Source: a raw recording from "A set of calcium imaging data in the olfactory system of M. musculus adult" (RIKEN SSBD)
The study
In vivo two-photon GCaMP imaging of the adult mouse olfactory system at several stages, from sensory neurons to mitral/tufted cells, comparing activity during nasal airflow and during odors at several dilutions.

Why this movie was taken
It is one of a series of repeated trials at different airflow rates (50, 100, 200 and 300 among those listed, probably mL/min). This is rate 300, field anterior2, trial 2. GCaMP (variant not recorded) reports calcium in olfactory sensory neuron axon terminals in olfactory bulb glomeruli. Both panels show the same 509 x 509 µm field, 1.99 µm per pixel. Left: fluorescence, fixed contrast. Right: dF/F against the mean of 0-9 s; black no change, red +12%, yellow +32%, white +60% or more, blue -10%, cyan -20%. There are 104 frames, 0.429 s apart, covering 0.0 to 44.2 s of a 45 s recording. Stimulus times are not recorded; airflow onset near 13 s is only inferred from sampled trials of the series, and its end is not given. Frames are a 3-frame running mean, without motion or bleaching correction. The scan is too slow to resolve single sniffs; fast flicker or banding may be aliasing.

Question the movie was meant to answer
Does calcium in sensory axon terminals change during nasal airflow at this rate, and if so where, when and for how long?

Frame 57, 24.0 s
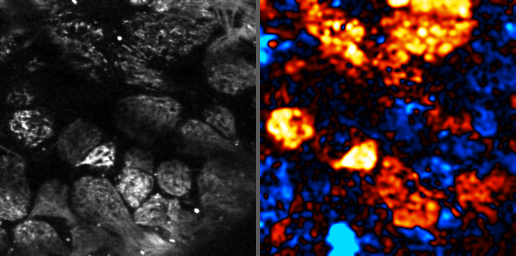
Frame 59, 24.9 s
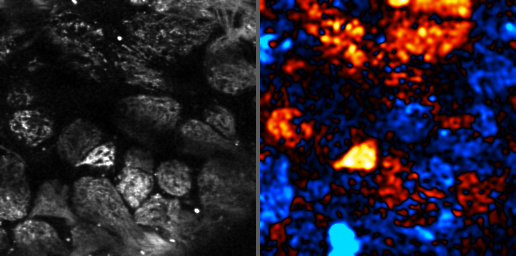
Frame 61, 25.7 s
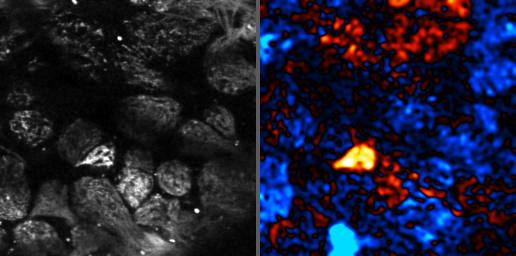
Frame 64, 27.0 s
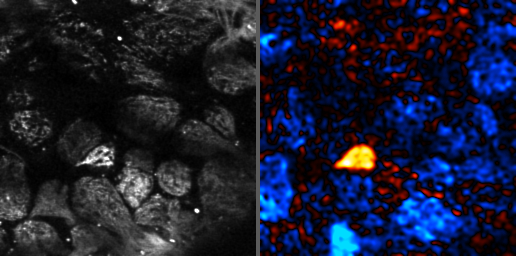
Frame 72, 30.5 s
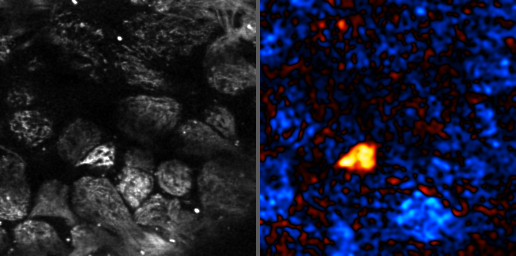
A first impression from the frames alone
One receptor population keeps its presynaptic calcium raised about 20 s after the other responders shut off. Frames: the glomerulus peaks near 50% at about 22 s, and is still about 22% at 44.2 s. The other clear responders reach baseline between about 25 and 27 s. Knowledge: GCaMP decay and calcium extrusion take about a second or two, as the neighbours show. Inference: these axons probably keep firing after airflow. Sticky trace odor, long-lived cAMP signalling or raised spontaneous firing could drive them. According to the summary the persistence recurs in the other trials at this rate. A purely mechanical drive should stop with the air, so this population may be sensing something other than pressure.

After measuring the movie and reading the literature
One smell-input cluster stays active after strong airflow
When strong air flow through a mouse's nose appears to stop, most responding smell-nerve endings go quiet within a few seconds, but one small cluster stayed brighter for ten to twenty seconds in all five strong-airflow recordings measured; the cause is untested, and lingering odor is one ordinary possibility.

What is missing comes first. No odor-free control, valve log, breathing trace or inert marker exists here, and the likely source paper could not be read. The cause is therefore untested, and even the airflow's end near 24 s is inferred from the signals.

What is seen is solid. One small wedge-shaped glomerulus stays raised after other activated axon terminals have fallen, in 5 of 7 movies: four at rate 300 (one of presumed identity) and, weakly, one at 200. In the main movie it is +48% at 20-24 s, +38% at 30-35 s and +24% in the last frame, as the first reader said. Segmenting the response gives six activated regions; only this one keeps a large tail, +14 to +31% at 30-40 s in the 300 movies.

Several measurements narrow the claim. At 50 and 100 (0 of 2) the late elevation is no larger than in glomerulus A. The tail has nearly gone by the end at 200 and in presumed 300_4. Small residues remain in other regions. The baseline itself wanders by -11 to +14%. A suppressed glomerulus also recovers slowly, so a slow offset is not unique to the target.

Imaging faults are unlikely: drift is small, texture is unchanged and the surround is nearly flat. Averaging over 1.3 s cannot stretch a response to 10-20 s. An axial shift of this one glomerulus cannot be excluded.

The response falls partly with its neighbours, then fades with bumps. The fast part argues against terminals simply unable to clear calcium. Bumps larger than those elsewhere in the field suggest renewed input, though similar ones precede airflow in the main movie and some fluctuation is shared field-wide. I favour a trace odor retained or re-inhaled, at about 40%. Slow receptor-specific termination, after-discharge and local calcium handling remain open.

A second observation bears on this. At 50 and 100 (2 of 2), an upper-right glomerulus silent during airflow rises from about 29 s, averaging +55% and +28% at 32-42 s; it does so in 0 of 5 movies at 200-300. This may reflect chemistry arriving late, or an unrelated odor event. Its opposite dependence on rate is unexplained.

The nearest opened paper attributes small post-odor transients to incomplete clearance (PMC6597857). What is left as new is a single airflow-responsive glomerulus lasting 10-20 s. The first reader's observation stands; its reading as persistent firing and non-pressure sensing is plausible but unproven.

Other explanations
1. Slow response termination in this receptor population (cAMP or ciliary calcium), about 22%. For: slowed termination prolongs OSN responses in NCKX4 knockouts (PMC8092659); simple explanation of a rate-dependent tail. Against: that account predicts spike block rather than raised terminal signal; bumps suggest renewed input.
2. Raised spontaneous or breathing-driven firing, including a mechanically triggered after-discharge, about 15%. For: glomerulus-specific, partly airflow-driven basal activity (PMC13116878). Against: no breathing trace, so untested.
3. Local presynaptic cause (slow calcium extrusion, altered inhibition), about 10%. For: one glomerulus. Against: part of the signal falls quickly with the neighbours.
4. Slow baseline wander, about 8% as a full account; it probably contributes. For: pre-airflow range -11 to +14%; presumed 300_4 starts on a slope of -1.25%/s; equal late elevation of target and A at 50 and 100. Against: tail follows the airflow response in 5 of 5 movies at 200-300.
5. Focus, motion, saturation, neuropil spill or display processing, about 5%. Against: drift, texture, ring and neighbour checks. Axial shift of one glomerulus is untested without an inert marker.
Not unique in slowness: the suppressed glomerulus (81,239) also recovers slowly, still -14 to -24% at 26-30 s in the 300 movies and -4 to +3% at 30-40 s. The target is the only large POSITIVE tail, not the only slow offset.

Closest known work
NEAREST OPENED: PMC6597857 (passages read): artificial inhalation with OSN and bulb imaging; small transients just after odor attributed to incomplete clearance. Same: activity after stimulus end. Left as new: airflow rather than odor, one OSN glomerulus, 10-20 s rather than a brief transient.
PMC13066794 (passages read): post-odor activity in mouse bulb glomeruli, odor information through a 50-s interval; says sensory neuron activity largely ceases after odor offset. Differs: output-cell dendrites, odor, mostly inverted pattern.
PMC8092659 (passages read): NCKX4 knockout OSNs have greatly prolonged responses. Differs: mutant, not receptor specific.
PMC13116878 (passages read): glomerulus-specific basal activity, partly airflow driven; cites airflow responses in about 50% of glomeruli. Differs: no offset kinetics in passages read.
PMC7335155, PMC8474650, PMC4585128 (opened): no match to my words; not read in full.
Patterson et al. 2013 (odor afterimage): seen only as a citation in PMC13066794. PMC2657066: not in the open collection.

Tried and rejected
Motion or lateral drift, saturation, ring spill, partial overlap of two glomeruli, duplicated movies or frames: checked, not supported as causes. Specificity by automatic segmentation: 1 of 6 activated regions has a large tail, with small residues in another. The late maps also contain small specks over 15%, such as (95,21) in trial 1 and (131,17) and (18,111) in trial 3, not glomerulus-sized. Bumps as breathing: only partly supported, because fluctuations are partly shared with non-responders. Single-exponential decay: rejected as a model. Carry-over between trials: suggestive only; trial order and intervals unknown. Processing: the 3-frame mean spans about 1.3 s and the 4 um blur is far smaller than the glomerulus, so neither can make a 10-20 s tail; the baseline choice (0-9 s) and display offset change its size, not its presence.

